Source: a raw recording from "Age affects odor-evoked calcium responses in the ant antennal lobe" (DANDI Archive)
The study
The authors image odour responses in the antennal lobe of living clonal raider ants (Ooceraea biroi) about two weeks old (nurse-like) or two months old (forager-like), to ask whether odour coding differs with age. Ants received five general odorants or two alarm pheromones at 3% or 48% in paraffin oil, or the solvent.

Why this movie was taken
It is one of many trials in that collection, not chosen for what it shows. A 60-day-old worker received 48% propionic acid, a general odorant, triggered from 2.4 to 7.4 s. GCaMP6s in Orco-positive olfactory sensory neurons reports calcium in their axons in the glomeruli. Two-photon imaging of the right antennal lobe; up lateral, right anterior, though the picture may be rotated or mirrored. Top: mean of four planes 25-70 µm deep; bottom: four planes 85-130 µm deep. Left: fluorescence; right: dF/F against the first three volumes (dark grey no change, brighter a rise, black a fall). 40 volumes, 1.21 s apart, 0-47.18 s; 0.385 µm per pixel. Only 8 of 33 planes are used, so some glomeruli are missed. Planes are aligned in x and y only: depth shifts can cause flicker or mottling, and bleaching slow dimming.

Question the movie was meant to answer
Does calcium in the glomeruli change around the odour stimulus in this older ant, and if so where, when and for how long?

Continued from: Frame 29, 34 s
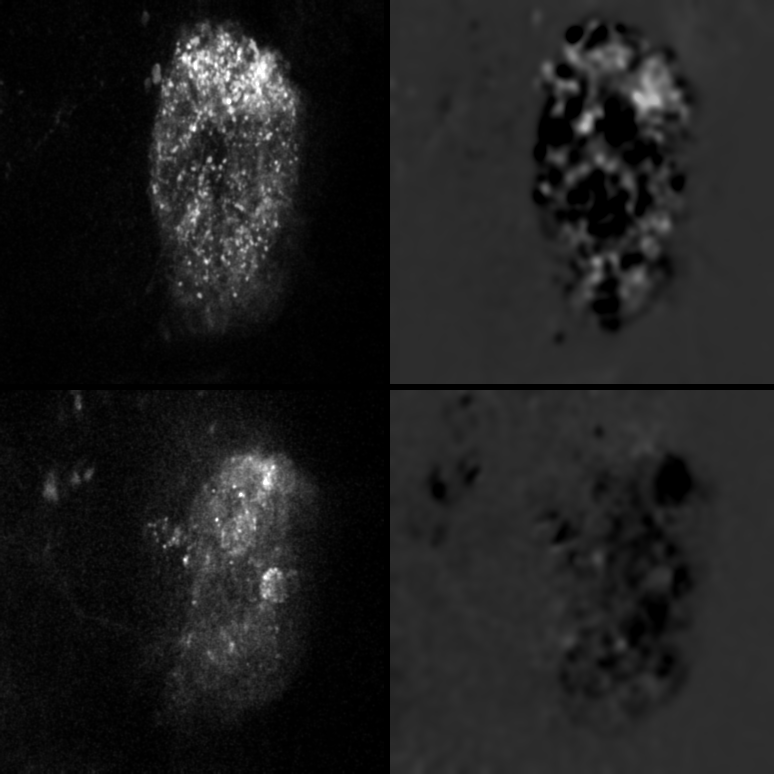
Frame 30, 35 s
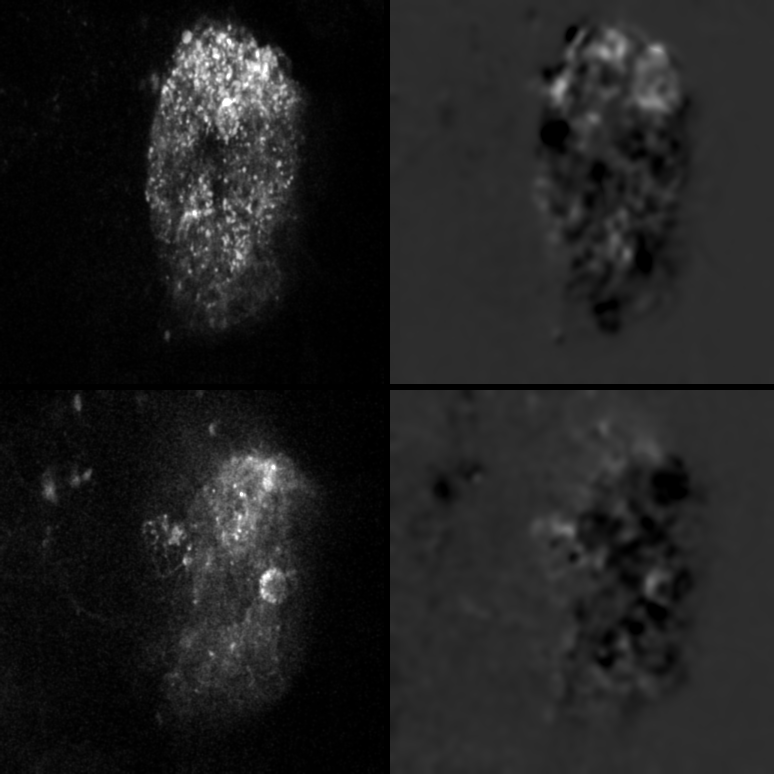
The brain recoils from the third movement within one volume, but its two levels do not settle together, so sensory-axon calcium is still masked by position. The superficial lobe loses most of its large dark areas, and its bright central spot and dense puncta return. Fast reversal with restored structure fits tissue springing back, whereas a calcium recovery would not rebuild the puncta pattern. Meanwhile the deep lobe becomes more mottled, and the cluster posterior to it swings from below to above baseline. The tissue probably deforms unevenly, or was still moving as successive depths were scanned.

The rounded deep glomerulus again shows a bright rim around a dimmer core, but its dF/F rise returns only as a crescent with dark borders, which points to displacement rather than renewed input. The superficial posterolateral fall re-emerges round and sharp, so it outlasts the movement; lasting displacement or reduced axonal calcium could both explain that. The opposite anterolateral changes persist at the two levels.

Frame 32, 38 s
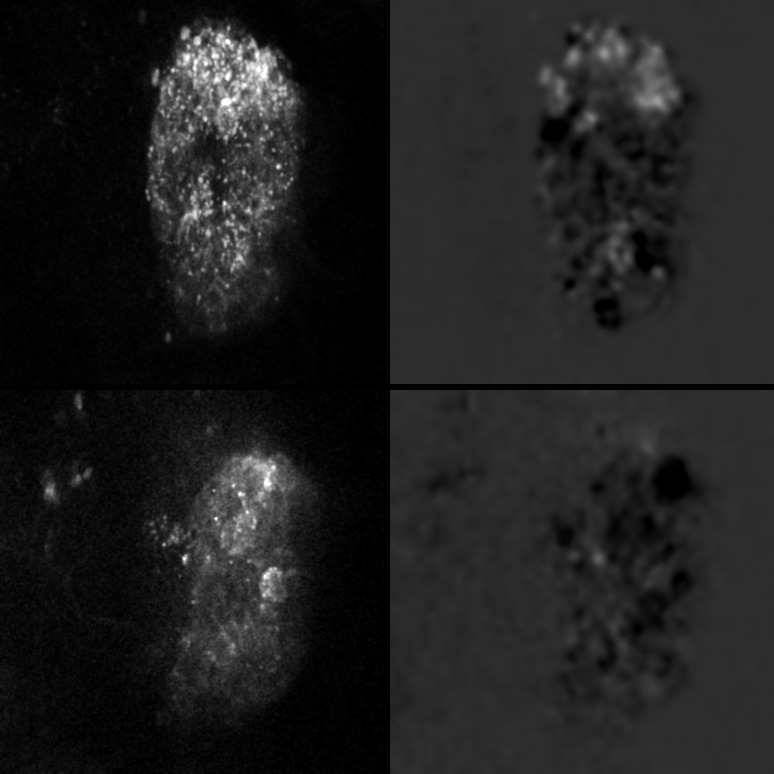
The brain relaxes at 36 s, then slips again in depth by 38 s, taking the rounded deep glomerulus with it. Its dF/F fills in weakly at 36 s and falls below baseline one volume later, as its raw outline flattens anteriorly and a dark spot appears at that margin. Axonal calcium clearance should fade the glomerulus without reshaping it, and GCaMP6s would usually take longer. The cluster posterior to the lobe thins to scattered puncta at the same moment, as it did at 17 and 34 s. This repeated coupling shows that position now sets most of the glomerulus's variation. It does not overturn the earlier rise, which was larger, built up over several volumes and kept the resting pattern of varicosities.

The superficial lobe changes less, keeping its bright central spot while small dark areas return, so the levels still move unevenly. Its anterolateral rise persists as the deep anterolateral fall becomes round and sharp. That pairing still suggests bright neuropil has shifted between levels, rather than delayed input or inhibition.

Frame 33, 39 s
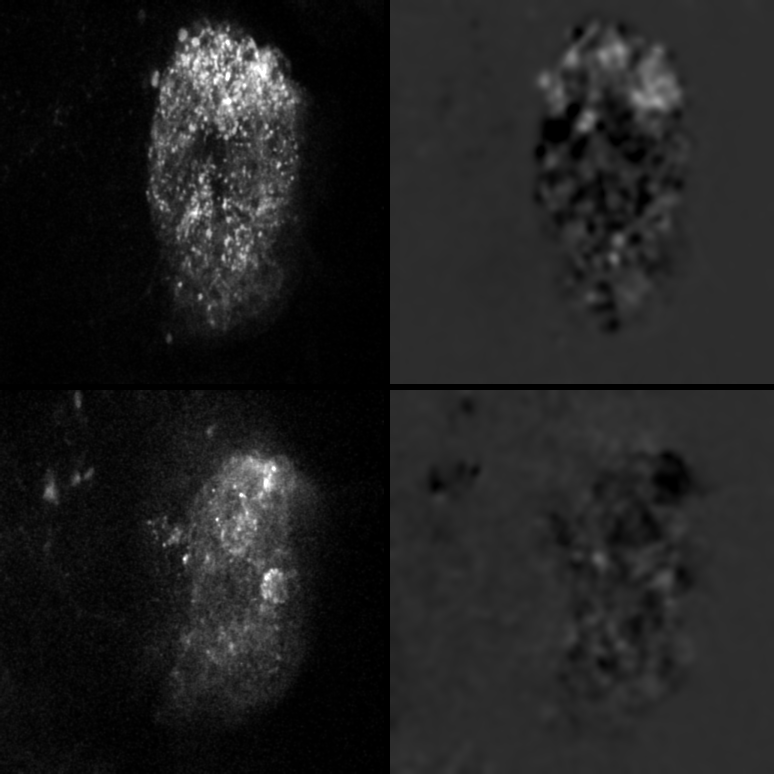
The brain is displaced again about 31 s after the pulse, mainly at the superficial level, and no new sensory-axon response can be separated from it. Fine dark mottling spreads through the middle of the superficial lobe within one volume as its bright central spot dims. A compact anteromedial fall disappears at the same time, and a smooth, glomerulus-sized pale area lies nearby, as in the movements at 17 and 34 s. This repeated coupling makes a depth shift much likelier than release from inhibition followed by excitation, and further weakens the early idea of weak odour input there.

The rounded deep glomerulus regains a fuller outline and returns to baseline without new odour, so it has probably slipped partly back into the imaged depth. The deep anterolateral fall becomes slightly paler, but it remains strong opposite the superficial rise, so the pair still fits neuropil shifted between levels. The superficial posterolateral fall persists but grows less regular, leaving lasting displacement or lowered calcium unresolved.

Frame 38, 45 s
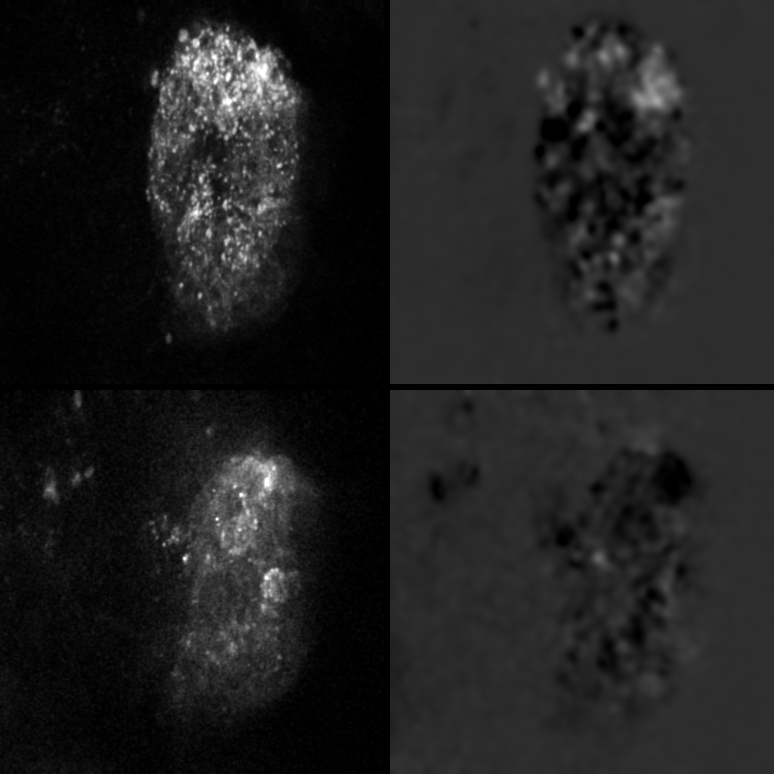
The brain now stays displaced rather than springing back, so about 37 s after the pulse its sensory axons still show no odour response separable from tissue position. The superficial lobe keeps its dark puncta-sized mottling throughout, unlike the first and third movements, which largely reversed within one volume. A slow drift or sustained muscle tone could hold it there, and bleaching may deepen the dark background.

The deep tissue instead moves back and forth on top of this offset. The cluster posterior to the lobe drops at 41 s, partly recovers by 42 s and falls again by 44 s. The rounded glomerulus dips below baseline at 41 s, returns just above it at 42 s, then falls to about 8% below it at 44 s, with its outline clipped anteriorly. Such paired reversals fit a changing depth better than a decay of axonal calcium.

The anterolateral pair is steady through these swings, about 25% above baseline superficially and nearly 20% below it in the deep planes. A lasting offset of bright neuropil between levels explains that better than late input, which should decay.

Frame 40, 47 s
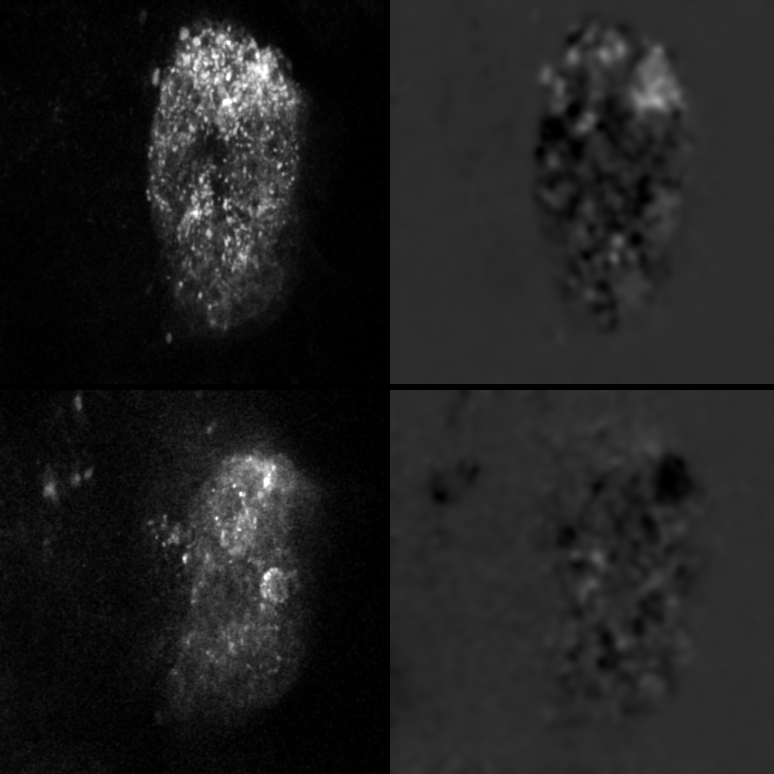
The brain relaxes slightly as the recording ends, about 40 s after the pulse, and its sensory axons show no new odour response. Superficial mottling softens by 47 s and the dark spots in the deep lobe thin out, while the cluster posterior to it partly recovers. The superficial posterolateral fall blurs in that same volume, which favours displacement over lasting inhibition, although the area is still about 15% below baseline. The opposite anterolateral changes remain, so the tissue there has probably not returned to its baseline depth.

The rounded deep glomerulus regains a fuller raw outline, and its resting pattern of varicosities is well matched, yet its dF/F is patchy and at baseline. A restored shape without the earlier rise supports real calcium entry at about 7-15 s that has since decayed, although bleaching or a small depth difference could hide a remnant.

Overall, this trial shows no strong, widespread Orco-neuron recruitment in these planes. That glomerulus carries a probable sparse response: it rises between 6 and 7 s, peaks near 10 s and falls to about half by 13-15 s. Early movement blurs its exact onset, and the movement at 16 s hides the end of its decay.

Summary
The ant's antennal lobe receives axons from olfactory sensory neurons, generally sorted by receptor into glomeruli. When these neurons fire, calcium enters their terminals, and GCaMP6s reports this input rather than the lobe's output. The axons were at rest at 0-2 s. At 4 s, just after the odour trigger, the brain probably shifted, and it moved most of the way back by 5 s. From 6-7 s a smooth rise filled one rounded glomerulus at the deep anterior edge, with a weaker patch anterolaterally. The glomerulus peaked about 22% above rest near 10 s and had declined to about 12% by 13-15 s; the anterolateral patch peaked at about 10% near 8 s and was gone by 15 s. A thin process posterior to the lobe brightened abruptly at 8 s and faded by about 15 s. A second movement clipped the glomerulus at 16-17 s. Afterwards it recovered only partly and fluctuated with position. From about 24 s the anterolateral neuropil slowly brightened superficially and darkened in the deep planes, probably because it tilted or changed depth. More movement followed at 34 s and from 38 s. By 47 s the rounded glomerulus had its resting outline and brightness, while the anterolateral pair remained.

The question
Probably yes, but sparsely. I saw no strong, widespread rise in Orco-neuron calcium in the sampled planes, although weak or unsampled input could be missed. The rounded deep glomerulus is the best candidate: it rose from 6-7 s, peaked about 2 s after the pulse and had fallen by about half at 13-15 s. Its varicosities kept their resting pattern as they brightened, which favours calcium over displacement. A repeat propionic acid trial in the same ant shows a smaller rise, about 12%, in this glomerulus at 8-10 s, whereas an ethanol trial in the same ant shows no comparable rise. The weaker anterolateral rise is less certain. Early movement blurs the onset, and movement at 16 s hides the end. The later anterolateral changes cannot be assigned to odour. Without solvent and young-ant trials, this cannot show age effects.

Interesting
1. A thin, branching process posterior to the lobe brightened by about 80% within one volume at 8 s, while nearby bright spots barely changed. It also brightened at 8 s in the repeat trial and at 5 s with ethanol, so it is not specific to acid. It may be a labelled neurite responding to stimulation or arousal. Fairly sure of the rise, unsure of identity and cause. Test: trace it to its cell body and compare odour, solvent, air-puff and no-stimulus trials.

2. A compact fall in the superficial posterolateral lobe appeared around 8 s and persisted beyond 35 s, blurring by 47 s. A weaker fall occurred in the repeat trial but not with ethanol, so suppressed firing or presynaptic inhibition is worth testing. Its puncta pattern also changed, however, and displacement is likelier. Low confidence in inhibition. Test: repeated odour and solvent trials with a calcium-insensitive reference fluorophore, then GABA receptor block if the fall repeats.

3. The brain moved repeatedly, and its two levels deformed differently. Antennal, pharyngeal or body muscles could pull on it. The first movement may have been a reaction to acid, since the repeat trial moved in the same volume, but that trial also moved before its odour, and later movements here came without new odour. Confident of movement, unsure of cause. Test: film the muscles during full-volume imaging and compare movement timing across odour, solvent and no-stimulus trials.

